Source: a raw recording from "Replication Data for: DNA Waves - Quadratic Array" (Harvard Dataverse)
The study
Solutions of purified, fluorescently stained DNA are driven by pressure through a microfluidic channel holding a square array of fixed micropillars (pitch about 18 µm) and filmed. DNA length (1 to about 166 kbp), concentration, buffer and pressure vary between recordings. There are no cells or enzymes, and nothing is alive.

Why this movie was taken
It is one condition in the series: 5 kbp DNA, 422 ng/µL, 5x TE buffer with beta-mercaptoethanol (inferred 3%), nominal pressure 2000 mbar. The same solution was also filmed at 10, 100, 300 and 1000 mbar. Widefield fluorescence, 10x, mid-array (inferred from the file name). Grey is DNA-bound dye (YOYO-1); brightness roughly follows local DNA amount and illumination. Pillars and walls are dark. About 1.60 µm/pixel (inferred). 225 consecutive raw frames, 21.0 ms apart (exposure 19 ms), 12.63 to 17.35 s into a 30 s recording. Pressure on/off times and flow direction along the channel are not recorded. Fluid can pass several pillars between frames, and single molecules are not resolved. Contrast is fixed within this movie, so brightness cannot be compared with other movies. The excerpt was not chosen for its content and may be uneventful.

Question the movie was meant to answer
At this DNA length, concentration and pressure, how is DNA fluorescence distributed among the pillars, and does that distribution vary in space or time?

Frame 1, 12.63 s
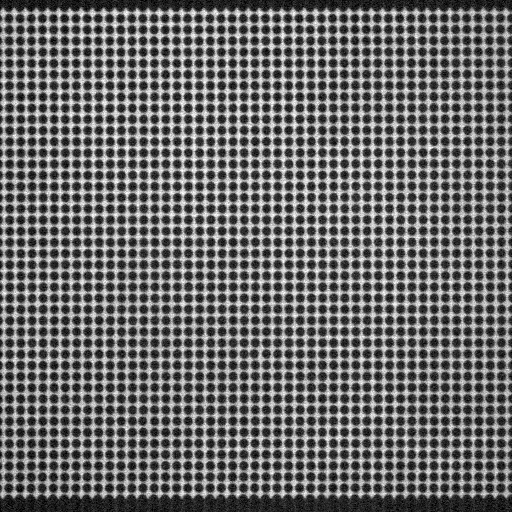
The system is a crowded solution of short DNA in a forest of fixed posts. Each 5 kbp molecule is a coil with a contour of about 1.7 µm, far smaller than the 18 µm pitch, so pillars should deflect the coils rather than sieve them. Linear DNA of 5.9 kbp begins to overlap near 150 ng/µL and to entangle only near 900 ng/µL (PMC6432451), so at 422 ng/µL these coils probably interpenetrate two to three deep without truly entangling. Pressure-driven flow shears and stretches coils as they squeeze between pillars, while thermal motion recoils them, probably within milliseconds to tens of milliseconds. In longer, concentrated DNA, elastic stress is known to gather DNA into waves. The experiment asks whether 5 kbp DNA at 2000 mbar, the strongest drive in this series, can do the same.

At this moment the DNA looks evenly spread from pore to pore and wall to wall, with no bands or bright clumps above the grain. Within each pore it is less simple. Junctions between four pillars outshine the narrow gaps, which optical blur could produce alone, but averaged over the array the gaps between posts that follow one another along the channel are also about 20% brighter than those between side-by-side posts. Sheltered DNA, aligned coils or slightly bent posts could each cause that. One frame cannot show whether the solution is flowing.

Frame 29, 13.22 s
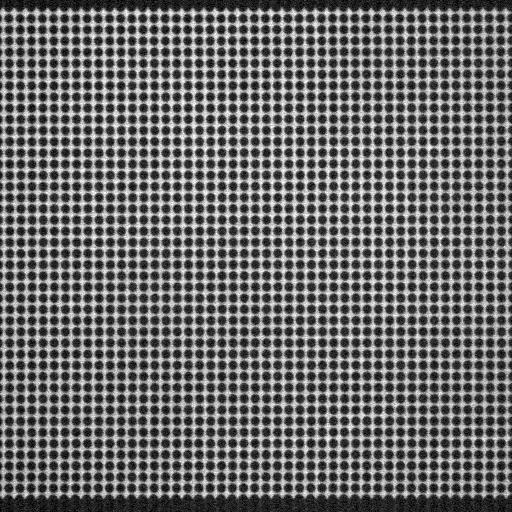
The DNA stays evenly spread among the pores over these 0.6 s. YOYO-1 fluorescence keeps the same level and layout between the pillars, with no band or clump forming or travelling above the grain. The faint broad shading holds its place relative to the posts, which favours uneven illumination over a drifting concentration difference.

A steady picture does not mean still fluid: if each coil swept away is replaced by solution of equal concentration, flow is invisible here. Individual coils may well be stretching in the gaps. Chain length offers a reason why they might stretch without organising their neighbours: in related work on DNA in such arrays, no waves formed when the DNA contour was shorter than the spacing between pillar rows (PMC10893274), and here it is about ten times shorter. Alternatively, fluctuations may exist but be averaged away within a 19 ms exposure, so this interval argues only against large, slow or stationary DNA waves.

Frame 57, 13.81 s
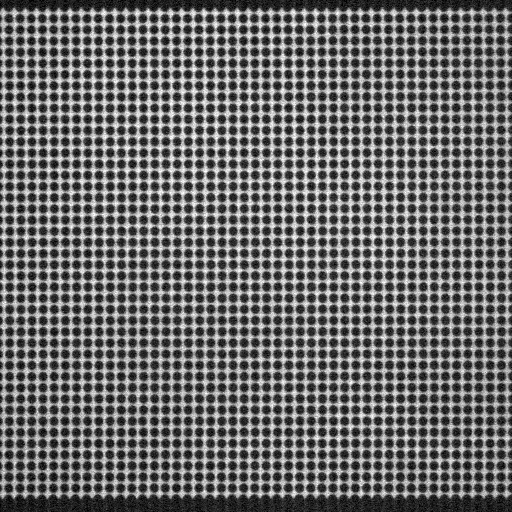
The DNA remains evenly mixed, and nothing visibly changed over these 0.6 s. YOYO-1 fluorescence differs between moments only by grain that does not persist or travel, including in the area that varied most.

The steady level around each post also argues against progressive trapping: coils sticking to pillars or clogging gaps would probably build lasting bright rims or plugs, and none appear at this resolution. Fluorescence does not visibly fade either, which fits fresh molecules continually replacing illuminated ones, but slow bleaching in still fluid would look the same over so short a time.

About 1.2 s of uniformity now makes a slow wave crossing this region less likely. It does not show that the coils are unstretched, because chains can elongate and recoil in every gap without changing the local amount of DNA.

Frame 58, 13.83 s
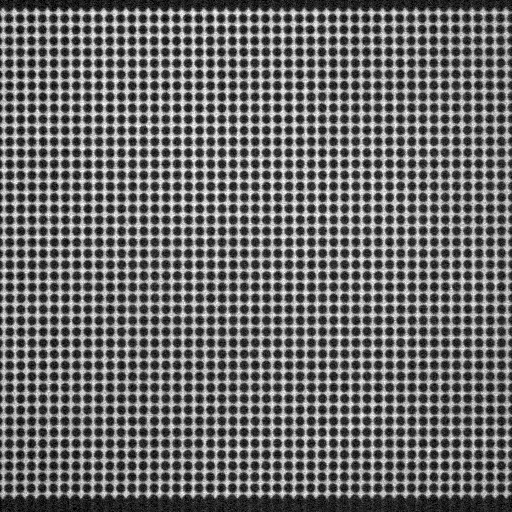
The DNA remains evenly spread among the pores across this single 21 ms step, with no change in YOYO-1 fluorescence beyond the grain.

The short interval tests something the earlier comparisons could not: whether DNA is redistributed quickly, between consecutive exposures. A broad wave of concentrated and depleted solution, several pillars long, should appear in one or both frames and be displaced between them, and neither frame shows one. Motion during the exposure would smear fine structure mainly along the flow, so steady DNA-rich and DNA-poor lanes several posts wide, running with the flow, should survive that blur, and none stand out either.

The coils are therefore probably carried through as a nearly uniform solution, if flow is on. Elastic stress could still disturb the flow, because a uniform solution stays equally bright while its chains stretch and recoil. Weak fluctuations within a single pore could also be lost in grain and blur.

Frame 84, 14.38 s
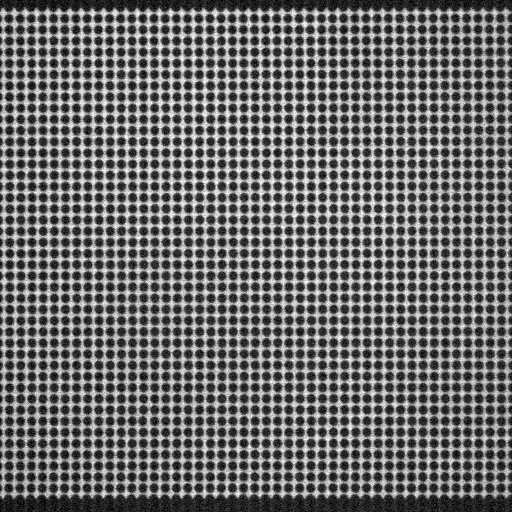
The DNA stays evenly spread among the pores, with no visible change over this 0.55 s. YOYO-1 fluorescence keeps its level and layout from wall to wall, and where it varied most, only non-persistent grain differs.

The molecules' own diffusion helps interpret this. By my estimate, a 5 kbp coil diffuses only one or two micrometres in this time, much less than one pillar spacing. Diffusion alone could not quickly erase DNA-rich and DNA-poor regions several pillars wide, so the solution probably never formed them here, rather than forming and smoothing them between views.

The movie supports absence of visible DNA redistribution, not absence of chain stretching or velocity fluctuations, and still does not show whether flow is on.

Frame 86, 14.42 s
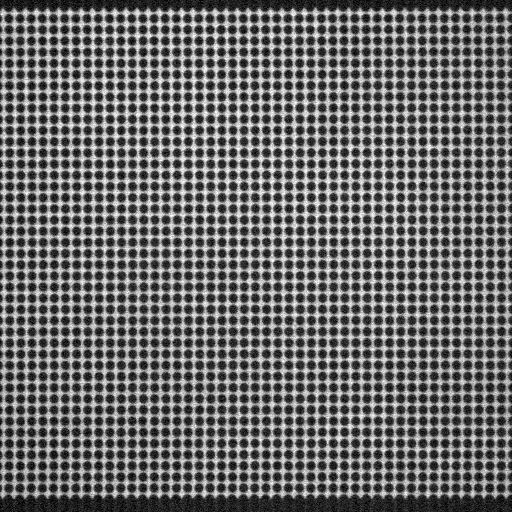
The DNA stays evenly spread across three consecutive exposures spanning 42 ms, with no visible redistribution. YOYO-1 fluorescence keeps its level around the pillars, and the grain in the area that varied most neither persists nor moves from pore to pore. By my estimate a coil diffuses only about half a micrometre in this time, so any DNA-rich or DNA-poor patch spanning several pillars would have to be carried out of view by flow, not erased by diffusion, and none is seen arriving or leaving.

Crowding alone may be the wrong kind of contact for gathering DNA. In other work, linear DNA moves as an unentangled chain below about six times its overlap concentration and is slowed by entanglements only above it (PMC6432451). These coils, at two to three times overlap, should interpenetrate yet slip past one another, sharing little lasting stress. This is inference: the frames do not measure chain stretching, stress or flow.

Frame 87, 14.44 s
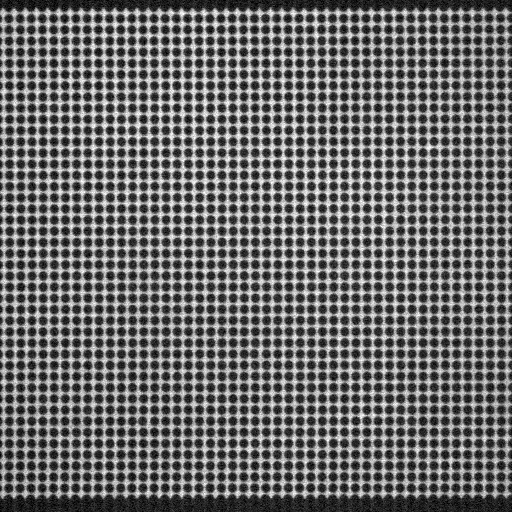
The DNA stays evenly mixed over this further 21 ms, with no visible redistribution. YOYO-1 fluorescence keeps the same level around the posts and up to both side walls, and the area that varied most shows only changing grain, with no patch persisting or shifting from pore to pore.

One process may help keep the solution uniform. Where coils overlap, packing more of them into a pore raises the local osmotic pressure, which pushes them apart again. This probably opposes clumping within a pore, but over several pillars it would act far too slowly to erase a pattern between exposures. The absence of broad bands therefore still suggests that the flow, if on, is not gathering DNA here. Uniform fluorescence cannot reveal whether the chains are stretched or how fast they move.

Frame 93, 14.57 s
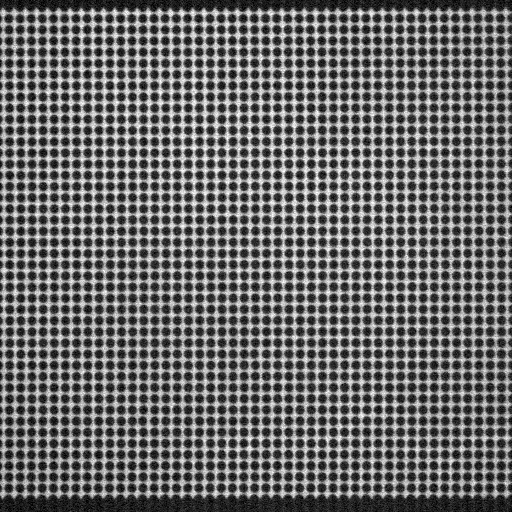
The DNA stays evenly spread through this unbroken 0.13 s, with no visible redistribution. YOYO-1 fluorescence holds its level around the pillars and along both side walls, and the area that varied most shows only grain that changes from one exposure to the next.

The run of consecutive exposures sets a rough limit on fast transport. In a companion recording of this solution at 1000 mbar, a bright object sweeps along the channel at 5 mm/s or more, so flow at 2000 mbar may reach about 10 mm/s. The field spans about 46 pillars, or 0.8 mm, which a DNA-rich patch would then cross in about 80 ms, appearing in roughly four exposures. Each exposure would smear it over about ten pillars, hiding small patches but not broad, strong ones. None appears, so the short coils probably share the pores evenly at these scales. Smaller or weaker fluctuations, chain stretching and the flow itself remain untested.

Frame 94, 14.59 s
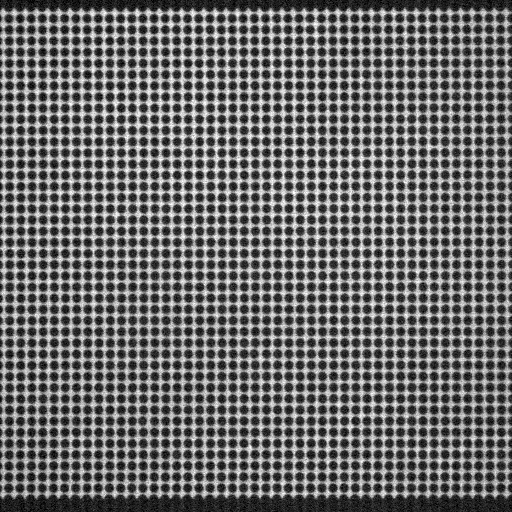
The DNA stays evenly spread over this further 21 ms, with no visible redistribution. YOYO-1 fluorescence keeps the same layout around the posts, and in the area that varied most only the grain differs, with no patch carried from pore to pore.

Whether a stretched coil forgets one post before meeting the next depends on the unmeasured flow speed. Scaling down from longer DNA, a 5 kbp coil probably recoils in a few milliseconds when dilute, and perhaps some tens when crowded. At about 10 mm/s it would reach the next pillar in about 2 ms and could arrive still partly stretched. Even DNA might therefore reflect weak stress shared among short, barely overlapping chains rather than complete recoil between posts. These frames cannot separate those explanations, or exclude slow or absent flow.

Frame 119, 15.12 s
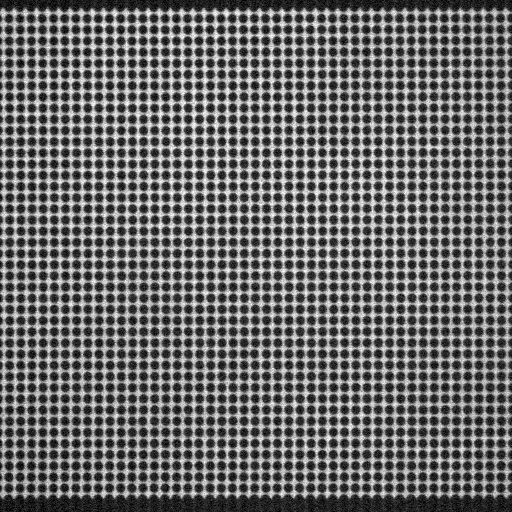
The DNA stays evenly spread over this 0.53 s, with no visible redistribution. YOYO-1 fluorescence keeps its level and layout from wall to wall, and the area that varied most shows only non-persistent grain.

Uniformity has now held in every view across about 2.5 s, which bears on whether a pattern is merely slow to develop. Scaling down from the 1.43 s reported for 48.5 kbp DNA (PMC10893274), a 5 kbp coil probably recoils in 50 ms or less, so this span covers at least fifty relaxation times. Distance matters as well as time: in longer DNA, waves needed about 50 rows of pillars to appear (PMC10893274), and a mid-array view probably lies beyond that. A lasting state without visible DNA waves is therefore likelier than a delayed one, although the unrecorded pressure timing still leaves slow or absent flow possible.

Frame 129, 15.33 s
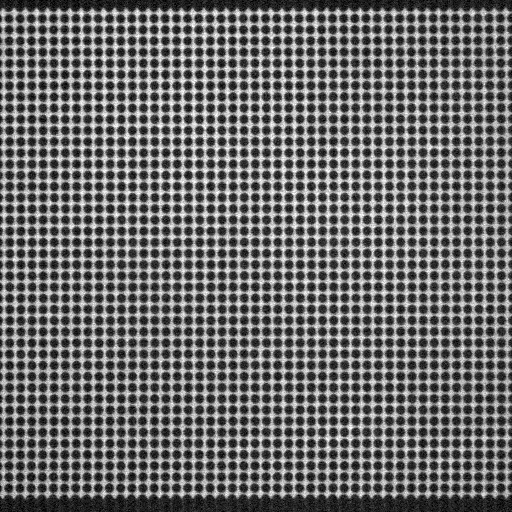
The DNA stays evenly spread over this 0.21 s, with no visible redistribution. YOYO-1 fluorescence keeps its level and layout, and the area that varied most shows only grain that neither persists nor travels between pores.

The channel edges bear on another way that flow can separate DNA from its solvent. In other flowing polymer solutions, stretched chains can drift away from solid walls and leave a DNA-poor layer. Here the pores beside one side wall match the interior and those beside the other are about 10% dimmer, but most of that dimming belongs to broad, fixed shading that also covers the rows further in. Strong depletion of a whole row is therefore unlikely, while a difference of a few percent cannot be judged. Coils this short probably have a weak tendency to drift, and flow around successive pillars may keep remixing them. A depleted layer only a micrometre or so thick would be lost in the optical blur, and still fluid would also leave the edges filled.

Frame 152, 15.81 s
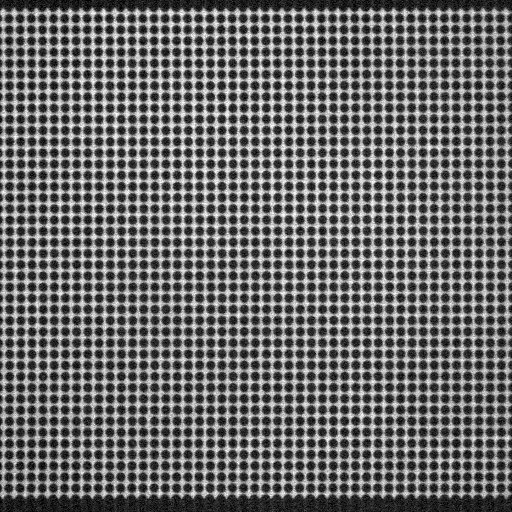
The DNA stays evenly spread over this 0.48 s, with no visible redistribution. YOYO-1 fluorescence keeps its level and layout around the posts and along both walls, and the area that varied most shows only changing grain.

The steady signal now spans about 3.2 s, which might seem to bear on molecular turnover. Illuminated YOYO-1 generates reactive oxygen that can break DNA, and mercaptoethanol is added to slow the cutting (PMC5561226). Molecules parked in view would be expected to dim, whereas flowing ones would be replaced before receiving much light. No fading is measurable, but a companion recording of this solution at only 10 mbar does not fade over 9 s either, so steadiness does not single out fast flow; protected dye and gentle light could explain both. Light-induced cuts could also shorten the chains, but quick passage would probably limit that damage, and fluorescence here cannot report chain length.

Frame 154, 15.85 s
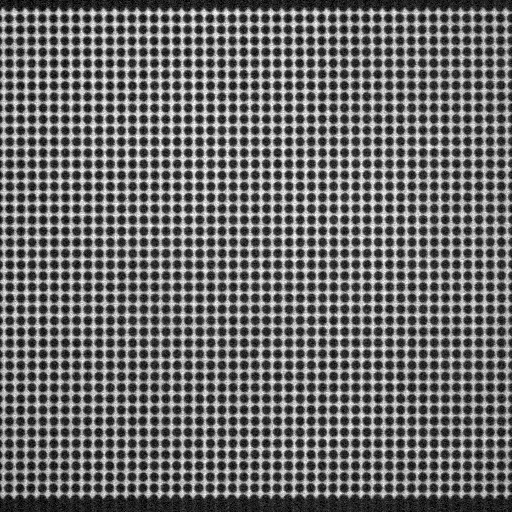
The DNA stays evenly spread across these three consecutive exposures, spanning 42 ms, with no visible redistribution. YOYO-1 fluorescence keeps its layout around the posts and along both walls, and the area that varied most shows only grain and no patch that persists or travels.

Flow faster than the 10 mm/s considered earlier would hide more. At about 40 mm/s, solution would cross the whole field during one exposure, smearing even broad bands that lie across the flow. DNA-rich and DNA-poor stretches of solution longer than the field should then make the whole array brighten and dim from one exposure to the next, and the total signal varies by only a few tenths of a percent. Short coils arriving from upstream are therefore probably delivered at a nearly constant concentration. Shorter alternating bands could average out at that speed, and still fluid would look just as steady.

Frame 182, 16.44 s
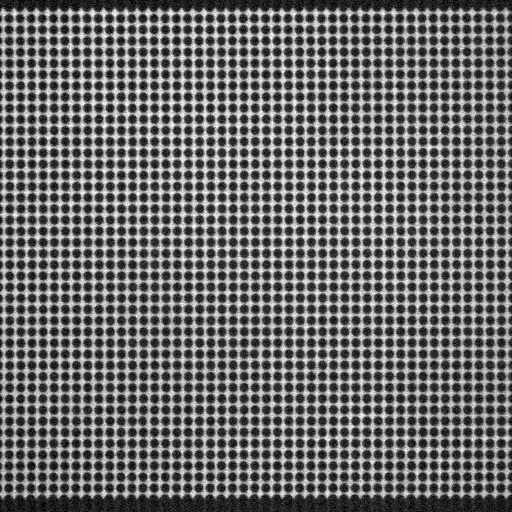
The DNA stays evenly spread from pore to pore over this 0.59 s, with no visible redistribution. YOYO-1 fluorescence keeps its level and layout, and the area that varied most shows only grain that neither persists nor travels.

Slow pockets of fluid are where a standing difference within the pore could arise. In a square array, fluid sheltered between successive posts along the flow usually moves much more slowly than fluid in the open lanes, and in longer, concentrated DNA, vortices form near posts and DNA accumulates in them (PMC10603618). Here the sheltered gaps are about 22% brighter than the gaps beside the posts, and that difference neither grows nor shrinks across about 3.8 s. Companion recordings of this solution give ratios of about 0.94, 1.00 and 1.08 at 100, 300 and 1000 mbar, but also 1.05 at 10 mbar, so the contrast broadly strengthens with drive without following it exactly. Coils may be held slightly longer in shelter, or align so that their dye absorbs light differently. Posts squeezed by the flow, as reported in similar devices (PMC10893274), or a small change of focus could mimic either. Progressive trapping is unlikely, because nothing accumulates.

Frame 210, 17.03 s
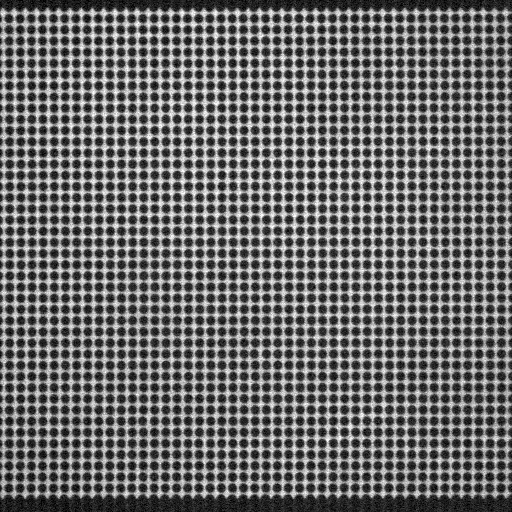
The DNA stays evenly spread among the pores over this 0.59 s, with no visible redistribution. YOYO-1 fluorescence holds its level and layout from wall to wall, and the area that varied most shows only grain that neither persists nor moves between pores.

Chemistry probably supports this as well as chain length. The phosphate backbones repel one another, and although salt in 5x TE should screen that repulsion beyond a nanometre or two, its EDTA binds the divalent metal ions that can help DNA strands associate. Coils pressed together in the gaps would therefore have little tendency to stick, and no lasting clump appears across about 4.4 s. Longer DNA in 5x TE still forms waves under flow (PMC10893274), so repulsion alone cannot explain the uniformity here; chains far shorter than the pillar spacing, and probably too short to entangle, remain the likelier main reason, provided flow is on.

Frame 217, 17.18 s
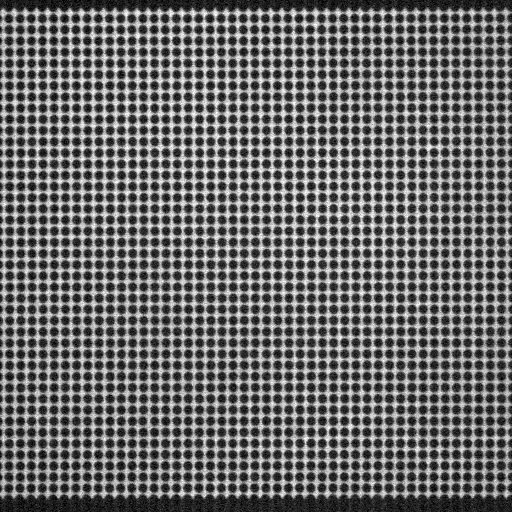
The DNA stays evenly mixed over this 0.15 s, with no visible redistribution. YOYO-1 fluorescence keeps its level and layout around the posts and along both walls, and the area that varied most shows only grain that neither persists nor moves between pores.

Counting molecules helps explain why ordinary thermal motion leaves no visible trace. At 422 ng/µL, I estimate nearly 80 coils per cubic micrometre, or roughly ten thousand in each pore per micrometre of channel depth. Random arrivals and departures would change that number by only about one percent, and less in a deeper channel or where overlapping coils resist compression. The grain is therefore probably mostly detection noise rather than single molecules coming and going. A visible pattern would need many thousands of coils to move together, which is not seen here, although weak collective fluctuations, chain stretching and the flow itself remain untested.

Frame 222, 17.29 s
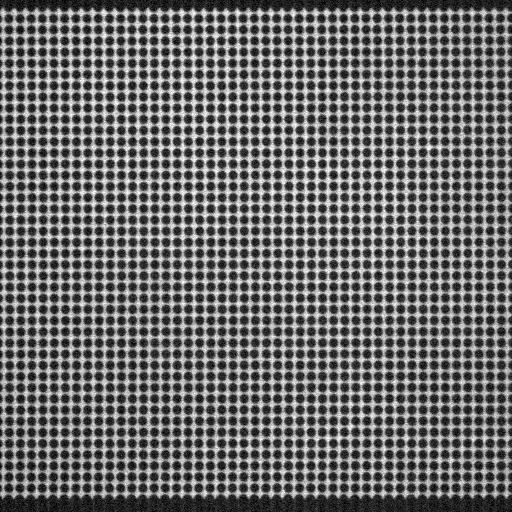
The DNA stays evenly spread over this 0.11 s, with no visible redistribution. YOYO-1 fluorescence keeps its level and layout around the posts and along both walls, and the area that varied most shows only grain that neither persists nor travels between pores.

About 4.7 s of uniformity gives a consistent answer for this condition: no DNA waves several pillars long are visible, while fast patches the size of one pore could be smeared away within an exposure. Chain length is probably a major reason. The longest DNA in the series, 166 kbp, has a contour of about 56 µm and can reach across three pillar rows, whereas a 5 kbp chain covers only a tenth of one spacing; related work found no waves when DNA was shorter than the row spacing (PMC10893274). By known scaling for dilute coils, I estimate that the long DNA also relaxes a few hundred times more slowly. Long chains could therefore link the flow at neighbouring posts directly, and short ones cannot. That comparison remains an inference, since this movie shows neither longer DNA nor the flow itself.

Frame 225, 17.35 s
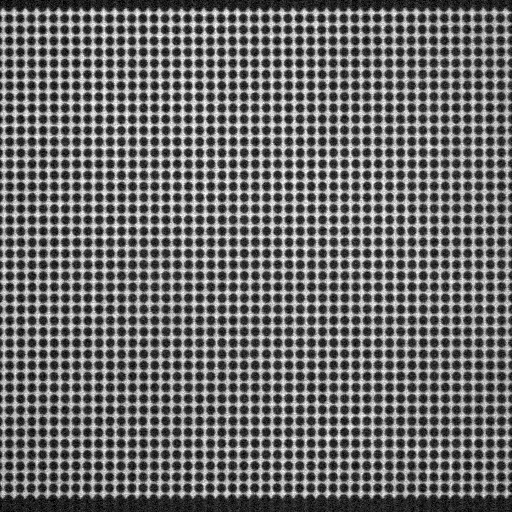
The DNA stays evenly spread over these last 63 ms, with no visible redistribution. YOYO-1 fluorescence keeps its level and layout around the posts and along both walls, and the area that varied most shows only grain that neither persists nor travels.

Across 4.7 s, then, the DNA distribution does not vary measurably in time, nor in space over distances of several pillars once the fixed shading is set aside. The one steady difference is inside the pore, where sheltered gaps between successive posts stay about 22% brighter than the gaps beside posts. If the 2000 mbar drive was acting, the simplest reading is that short, unentangled coils stretch and recoil without gathering their neighbours into waves. Fluorescence follows the amount of DNA and perhaps its alignment, not its motion or tension, so tracer particles would be needed to tell steady flow from elastic fluctuations at constant concentration, or from no flow.

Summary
The system is a crowded solution of 5 kbp DNA coils, probably two to three times above overlap but below entanglement (judged from 5.9 kbp DNA, PMC6432451), among fixed posts much farther apart than the coils are wide. Under flow, coils should stretch in the gaps and recoil by thermal motion, probably within 50 ms. In longer, concentrated DNA, stored elastic stress is known to gather molecules into waves.

Here the DNA stayed evenly spread from pore to pore from 12.63 to 17.35 s. YOYO-1 fluorescence kept its level and layout, without bands, travelling clumps or progressive fading, and local variations had no memory from one exposure to the next. Within each pore, sheltered gaps between successive posts stayed about 22% brighter than gaps beside posts. Diffusion is too slow to erase patterns several pillars wide between views, so such patterns probably never formed here. In related work, DNA shorter than the pillar-row spacing formed no waves (PMC10893274); these chains, with a contour a tenth of that spacing, fit that rule if the 2000 mbar drive was acting. The movie shows neither flow nor chain stretching.

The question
DNA fluorescence is distributed evenly among the pillars over distances of several posts, and it does not vary measurably in time: the total signal fluctuates by about 0.2% and drifts by less than 0.1%. Brighter junctions between posts are largely explained by optical blur, and the broad shading of roughly 10% is fixed in place and similar at 10 mbar, so it is probably illumination. The brighter sheltered gaps are a steady spatial difference that even blur does not explain.

The movie answers the question partly. Regular travelling bands about 0.3 mm long or longer, varying by 2% or more, would have stood out at flow speeds up to about 20 mm/s. It is unclear for weaker fluctuations and for small, fast patches, which a 19 ms exposure would smear. Companion recordings show bright objects carried along the channel at about 0.2 mm/s at 100 mbar and at least 5 mm/s at 1000 mbar. None passes in this movie, and pressure timing is not recorded, so uniformity cannot be firmly attributed to the response at 2000 mbar.

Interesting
1. The sheltered gaps are about 22% brighter than the gaps beside posts, against about 5% at 10 mbar and ratios rising from 0.94 to 1.08 between 100 and 1000 mbar. I am confident of the difference but not of its cause: DNA held in shelter, aligned dye, posts squeezed by flow (reported in PMC10893274) or focus. Filming a small, freely diffusing dye in the same array at the same pressures would separate DNA from geometry, and polarised imaging would test alignment.

2. Fluorescence does not fade over 4.7 s, but neither does it over 9 s at 10 mbar, so this is not evidence for fast renewal by flow. Stopping the pressure under the same illumination and measuring decay would show how fast the dye bleaches. Running recovered DNA on a gel would test for light-induced cutting.

3. Pores beside one side wall match the interior and those beside the other are about 10% dimmer, mostly within the broad shading. Strong depletion of a row is unlikely, but a few percent cannot be judged. Confocal imaging near the walls, with flow on and off, would test for a thin depleted layer. Tracer beads with faster imaging would reveal hidden vortices or velocity fluctuations, and DNA lengths just above and below an 18 µm contour would test whether length or relaxation time sets the onset of waves.

